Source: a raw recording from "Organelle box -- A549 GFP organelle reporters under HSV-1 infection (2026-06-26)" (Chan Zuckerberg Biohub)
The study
Live A549 human lung adenocarcinoma cells, each well carrying one GFP-tagged organelle marker, are left uninfected or given mCherry-tagged herpes simplex virus 1 (HSV-1) at MOI 3 and imaged by spinning-disk confocal. This field is from an infected well.

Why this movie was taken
It is one of 32 infected fields (wells B6, C6) filmed with this marker, alongside 9 uninfected fields (well A6), in a collection pairing organelle reporters with infection; it was not picked for what it shows. Four panels of one field: top left, GFP-tagged CLTA (clathrin-coated vesicles), maximum projection that may not span the whole cell depth; top right, label-free phase reconstructed from brightfield, one plane; bottom left, viral mCherry, which fills infected cells, one plane; bottom right, Hoechst (DNA), one plane. Seven frames, at 0, 3, 6, 9, 12, 15 and 18 h after virus was added; 0.352 µm per pixel. Contrast is fixed, fluorescence has gamma 0.7 and the brightest parts can saturate. Bleaching, drift and focus are uncorrected. Cells can move, divide or detach unseen between frames.

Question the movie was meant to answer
Do the clathrin marker, cell shape, viral mCherry and DNA stain change over 18 h after virus addition, and if so when and in which cells?

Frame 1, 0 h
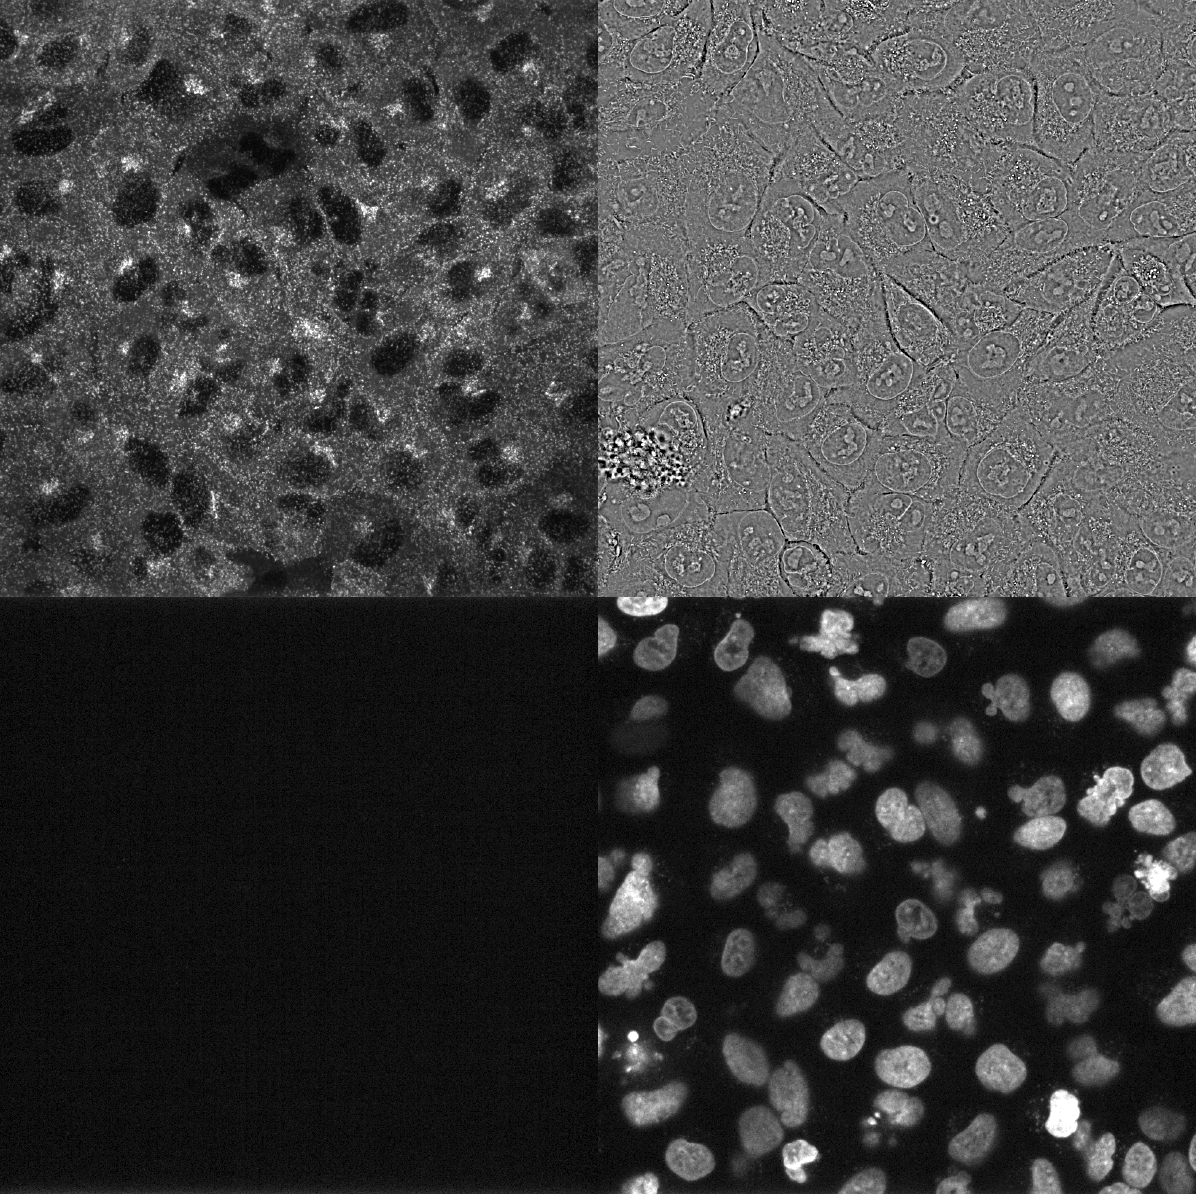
This is a confluent sheet of A549 lung carcinoma cells moving membrane and cargo by clathrin traffic. Clathrin light chain A, part of the triskelion, joins coats that bud vesicles from the plasma membrane during endocytosis and from the trans-Golgi network and endosomes during sorting. CLTA-GFP shows both pools: fine puncta scattered through the cells, and brighter clusters beside many nuclei, probably Golgi and endosomal clathrin. A diffuse haze fits unassembled cytosolic clathrin, and nuclei exclude the marker. A few cells carry little reporter, so expression already varies.

HSV-1 must enter, deliver its DNA to the nucleus, express its genes in a cascade and assemble capsids there, then acquire its final envelope from cytoplasmic membranes that in other work include trans-Golgi and endosomal ones. The experiment asks whether this disturbs clathrin organization, cell shape and nuclei.

At 0 h no cell shows viral mCherry above background, as expected before viral genes are expressed. Cells lie flat and joined, with clear nucleoli. Yet many nuclei are lobed or budded, some with micronucleus-like bodies, and one granular clump at the left edge, with bright DNA fragments nearby, looks like a dying cell. These defects precede detectable viral expression, so they probably reflect the line or its handling and cannot later be credited to infection.

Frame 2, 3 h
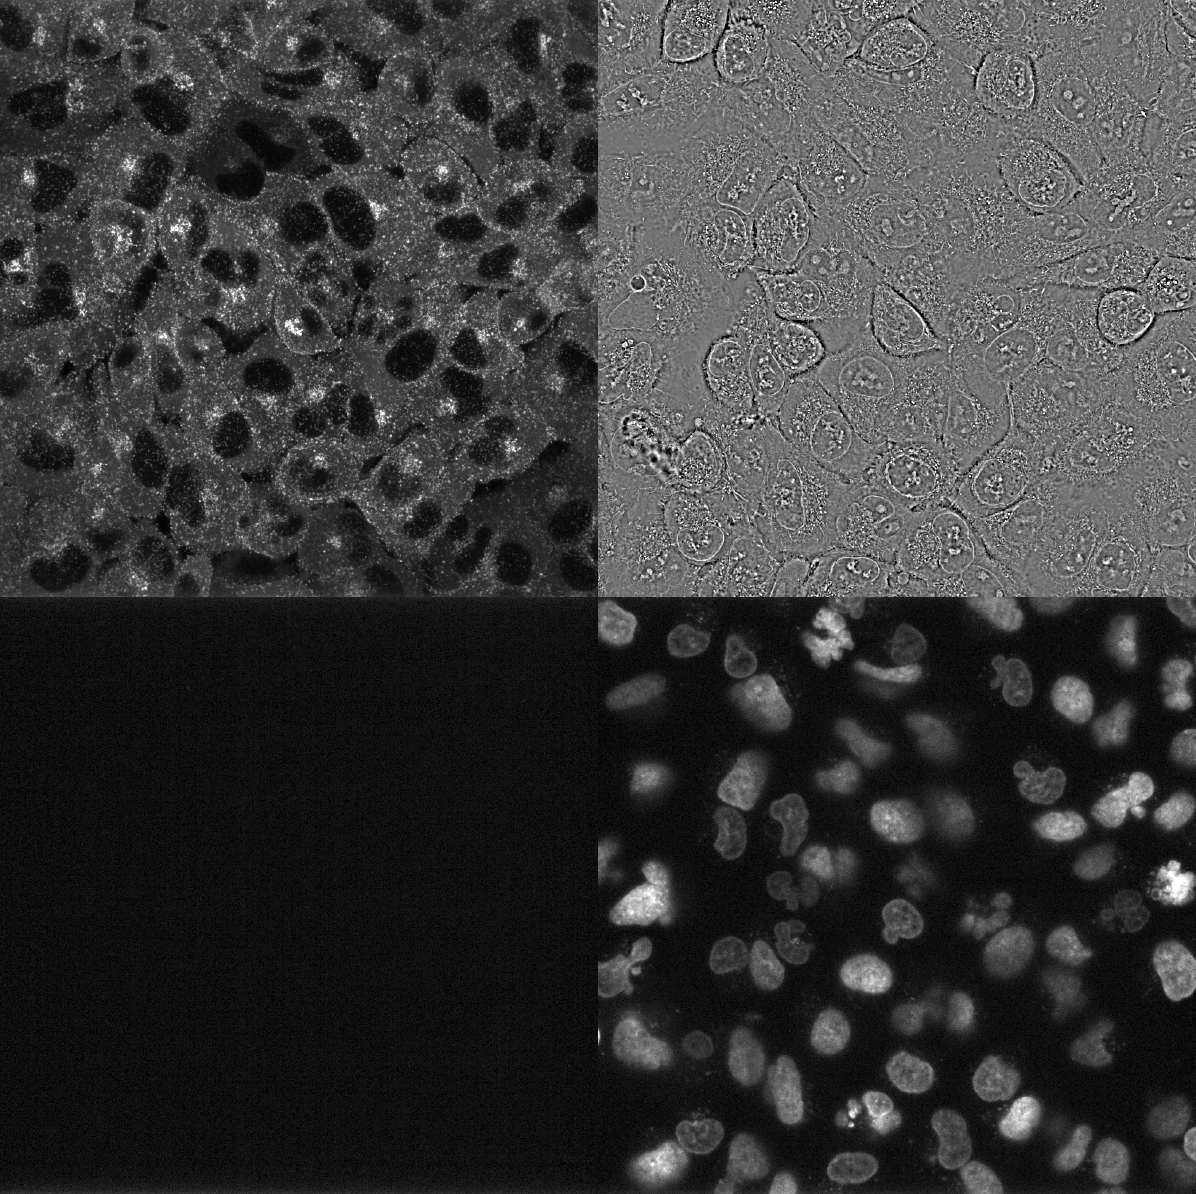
The epithelial sheet is loosening before any viral protein becomes visible. Several cells have drawn in their edges and thickened, with darker phase outlines, and narrow dark gaps now separate neighbours in the CLTA-GFP view where the sheet was nearly continuous. This suggests rising contractility or weaker adhesion. Early HSV-1 gene products could contribute, but so could handling, and this field alone cannot separate them.

Clathrin still occupies both pools. Puncta remain throughout the cells, while the juxtanuclear clusters stand out more as compact patches in many of them. Probably the retracting cells are gathering their Golgi and endosomes closer to the nucleus, though a thicker cell also stacks more clathrin into the projection.

Viral mCherry remains at background, so the reporter has not accumulated detectably; entry and early gene expression could already be under way. Most nuclei keep nucleoli and their earlier smooth or lobed forms. Uneven Hoechst sharpness probably reflects nuclei at different heights, not chromatin remodelling. The granular clump at the left edge has shrunk, consistent with a dying cell breaking up.

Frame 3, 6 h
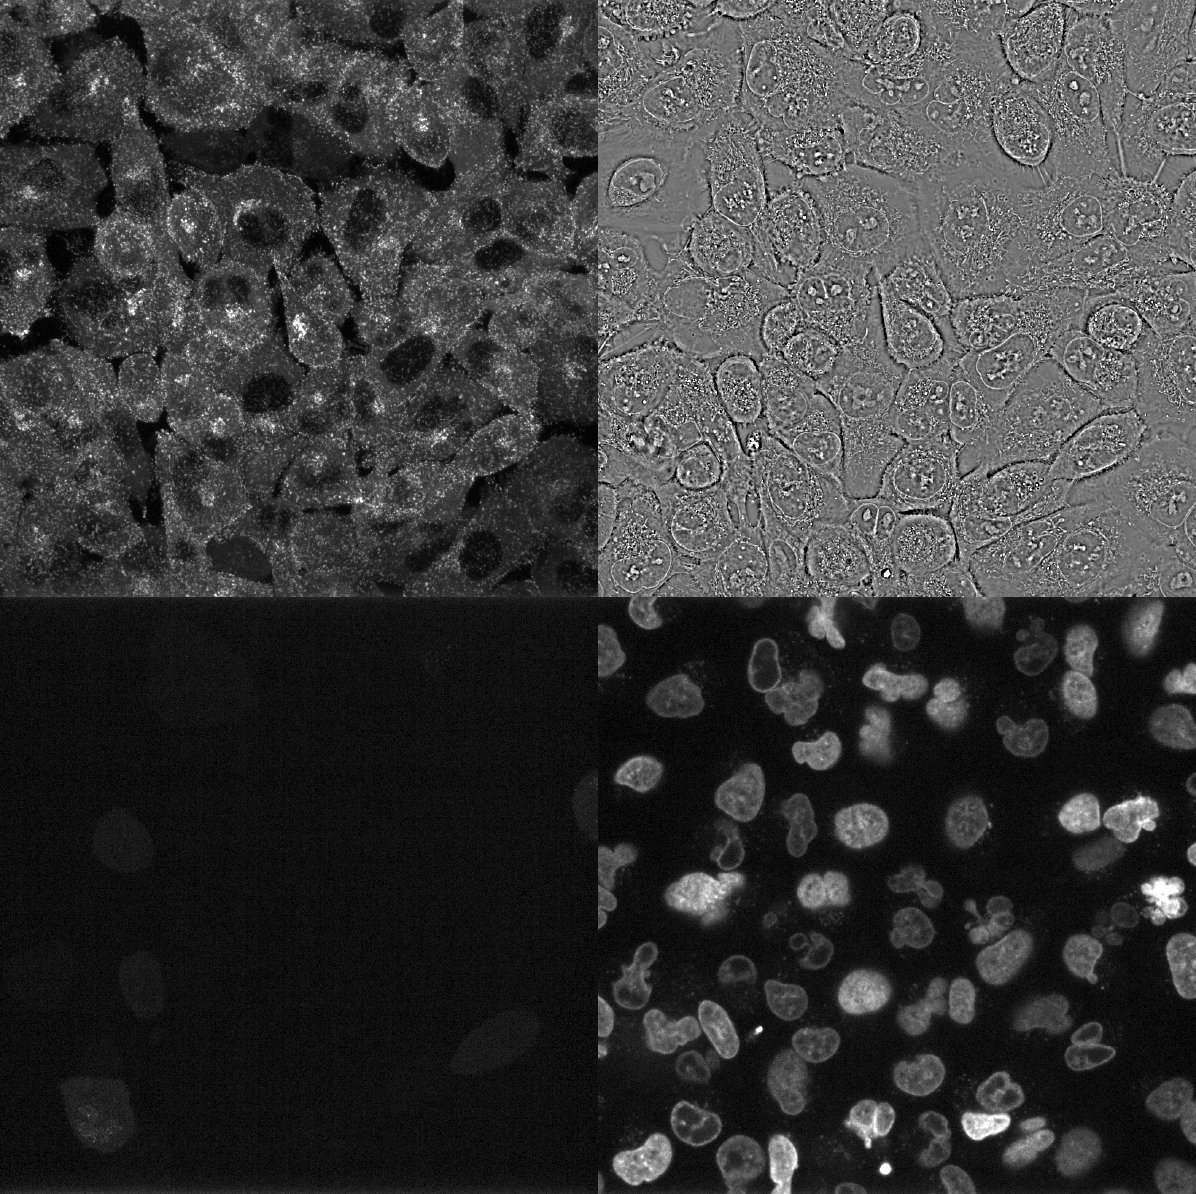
Viral gene expression has now become detectable, and it is asynchronous: about eight cells, roughly a tenth, show faint mCherry, the brightest near the lower left. Onsets differing by more than 3 h are known for HSV-1 even at high MOI (PMC5671993), so the dark cells may be uninfected or merely later. The brightest cell already holds fine mCherry puncta, so the viral product is not spread evenly from the start.

Several positive cells, including the oval one at lower right, are compact and thick-edged. Their nuclei also tend to have a Hoechst rim around a dim interior, clearest in the brightest cell. This fits host chromatin pushed outward by growing viral replication compartments (PMC6832731); uninfected nuclei show no such hollow rims, so focus alone is an unlikely cause. Lobed nuclei were there from the start and are not evidence of infection.

The sheet loosens further, with wider gaps and thin retraction fibres still tethering some cells. Mostly mCherry-negative cells take part, yet uninfected fields hold or gain cover over these hours, so early infection before the reporter shows is the likelier cause.

Clathrin puncta persist and more of them overlie nuclei. Some juxtanuclear clusters look looser while others stay compact, so no general dispersal of Golgi or endosomal clathrin is established.

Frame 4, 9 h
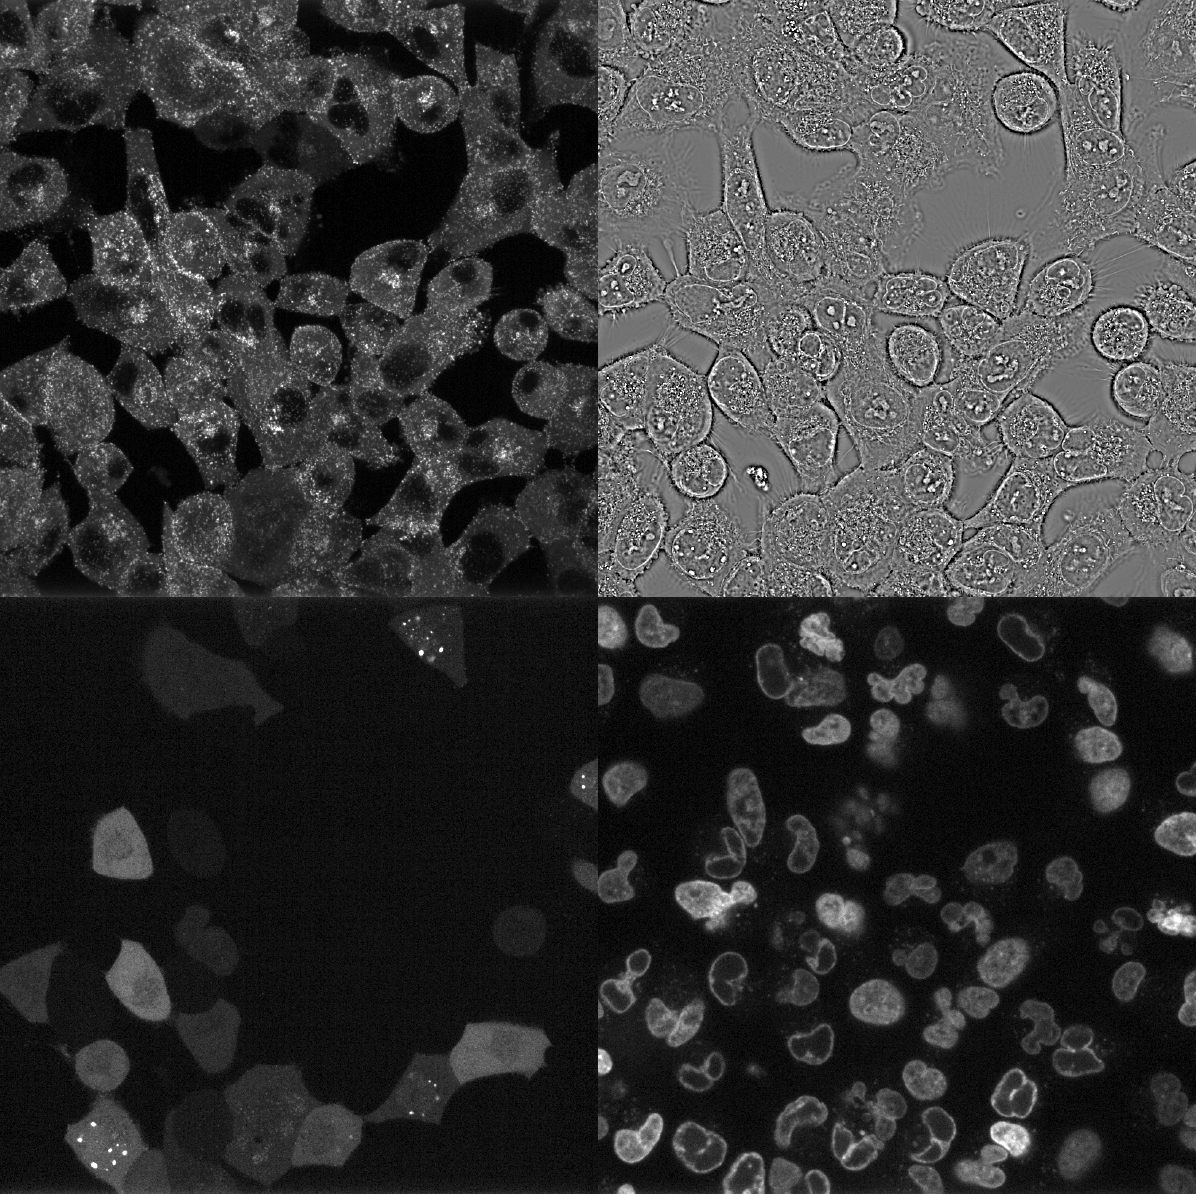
Viral gene expression has spread and strengthened, with about twenty-five cells, over a third, now showing mCherry at very different levels. The brightest have typically replaced an evenly filled nucleus with a Hoechst rim around a dark interior, while most mCherry-negative nuclei stay filled and granular. That pairing, and the lack of hollow rims in uninfected fields, strengthens the reading that replication compartments are pushing host chromatin to the nuclear edge. At least four positive cells also hold bright mCherry puncta. In one large multinucleate cell near the bottom, fine puncta lie over nuclear lobes, so some may be viral protein assemblies in the nucleus; others could be material in cytoplasmic organelles.

The sheet has broken into clusters around large bare gaps: cells covered nearly all of the field at 6 h and cover about three quarters now. Cells contract, several round up and some keep retraction fibres, suggesting lost adhesion. Uninfected fields are filling in by this time, which argues against general culture stress. Rounding includes mCherry-negative cells, so infection still below detection or signals from infected neighbours remain possible.

Clathrin puncta persist. Positive cells range from bright juxtanuclear clusters to a mostly diffuse haze, and some negative cells also vary, so no infection-specific loss of coats is evident yet.

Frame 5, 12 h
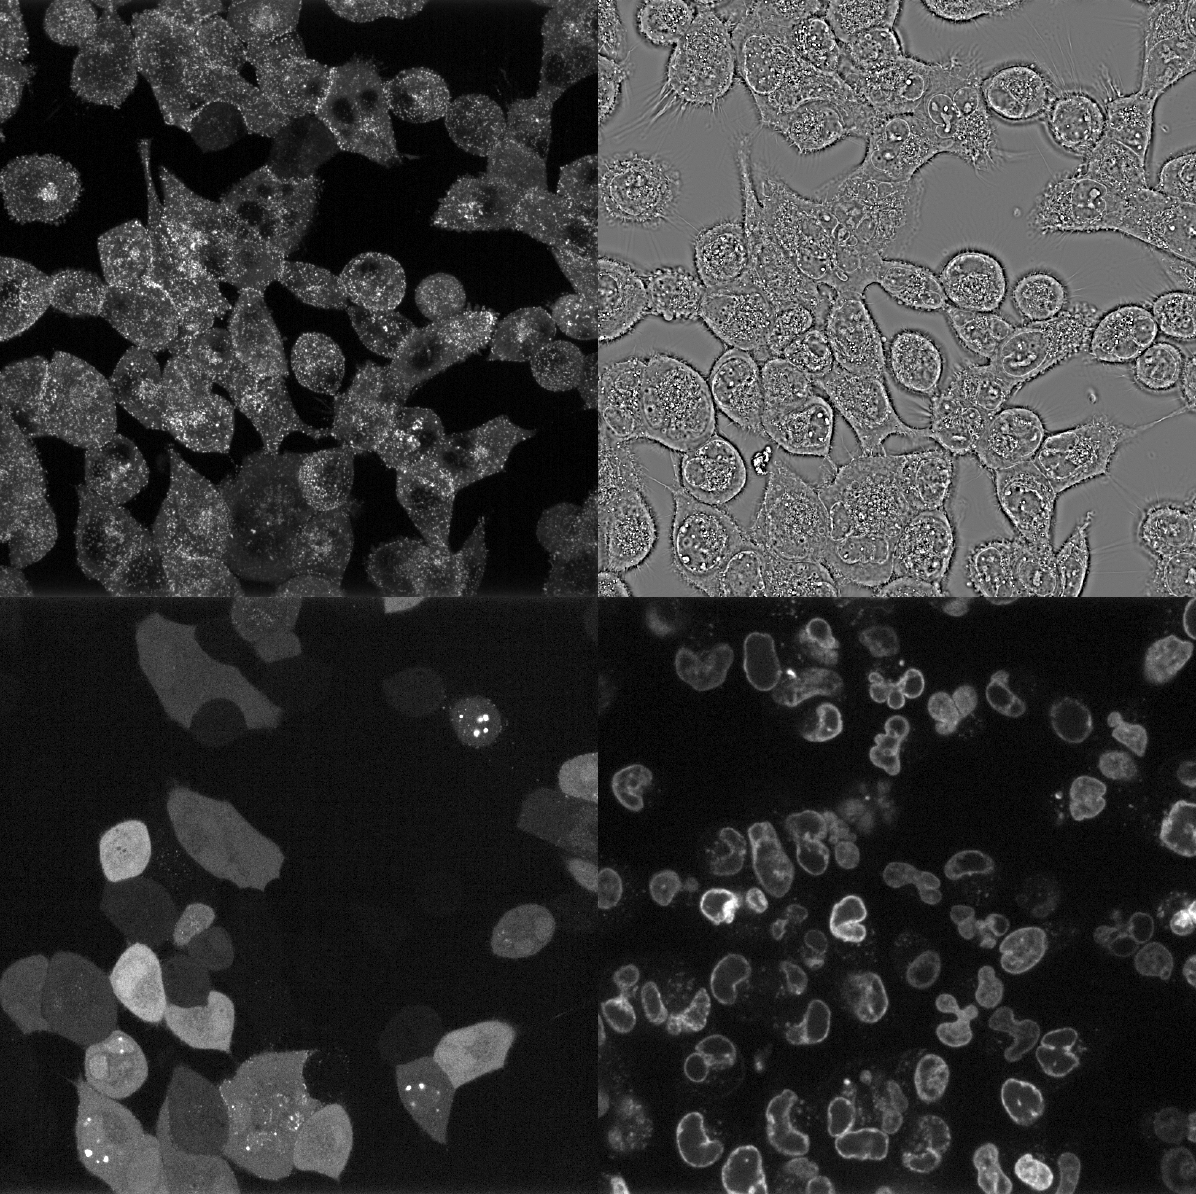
Viral gene expression keeps rising and recruiting cells: about two thirds of nuclei now lie in mCherry-positive cells, most already-positive cells are brighter, and a spread cell left of centre has gone from near background to clearly positive. In several bright cells mCherry is now brighter over nuclear lobes than cytoplasm, so the reporter or its fusion partner probably accumulates in infected nuclei. The large multinucleate lower cell has gained many bright puncta since 9 h: some lie inside rimmed nuclei and others line its outer edge, fitting viral protein assembling in the nucleus and at or near the cell surface better than lysosomes alone.

Hoechst rims around dark, sometimes crescent-shaped interiors are commoner, fitting expanding replication compartments. A few lie in cells with little or no mCherry, including two neighbours near the centre whose nuclei have hollowed while mCherry is barely above background. Replication may precede an easily detected reporter.

Cells continue to contract and round, widening gaps until they cover about two thirds of the field, yet most stay attached. One punctate positive cell has probably rounded and moved. Fine mCherry specks around several positive cells could be released particles, debris or material taken up by neighbours.

Clathrin puncta persist, but fewer cells show compact juxtanuclear clusters. Golgi and endosomal dispersal is plausible, but rounding confounds it and mCherry-negative cells change too.

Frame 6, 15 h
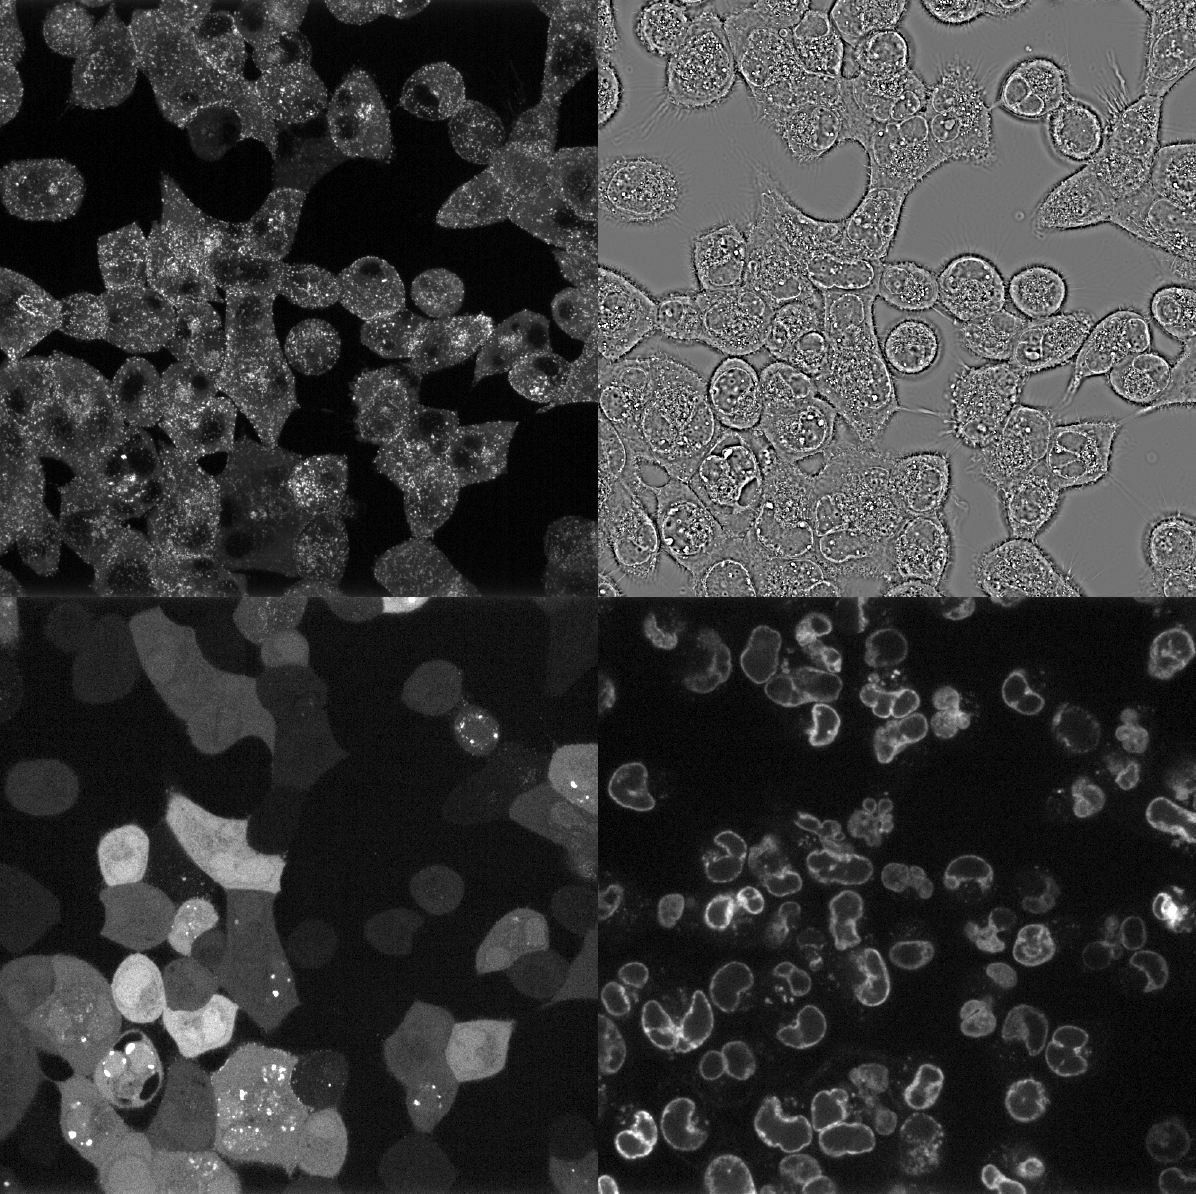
Viral gene expression now reaches nearly nine nuclei in ten. mCherry appears in many cells that were dark at 12 h, while the spread cell left of centre brightens sharply. The isolated cell at the left edge had begun to form a Hoechst rim around a mottled nucleus at 12 h, with mCherry still at background; its nucleus has now hollowed and the reporter is clear. This favours nuclear remodelling, probably by replication compartments, starting before detectable reporter; rims are now widespread.

Bright mCherry puncta appear in more cells. In the large lower cell they are coarser, and many lie inside rimmed nuclei, so viral protein assemblies are likelier than lysosomes for those. One strongly positive lower-left cell now contains large mCherry-free vacuoles beside bright puncta, probably swollen endosomal compartments or early degeneration.

Near the centre, the two weakly positive neighbours that met at a waist at 12 h now share one smooth outline and even mCherry around two nuclei. Virus-driven fusion is plausible, though tight overlap could mimic it.

Contraction has not simply continued: some lower-left cells have spread or regained contact, though large gaps remain. Clathrin puncta persist. An upper-right-of-centre cell, still without mCherry, drew in and now has a compact juxtanuclear cluster, whereas the left-edge cell's large cluster shrank as its reporter appeared. Clathrin change is therefore not uniform, and partly follows cell shape.

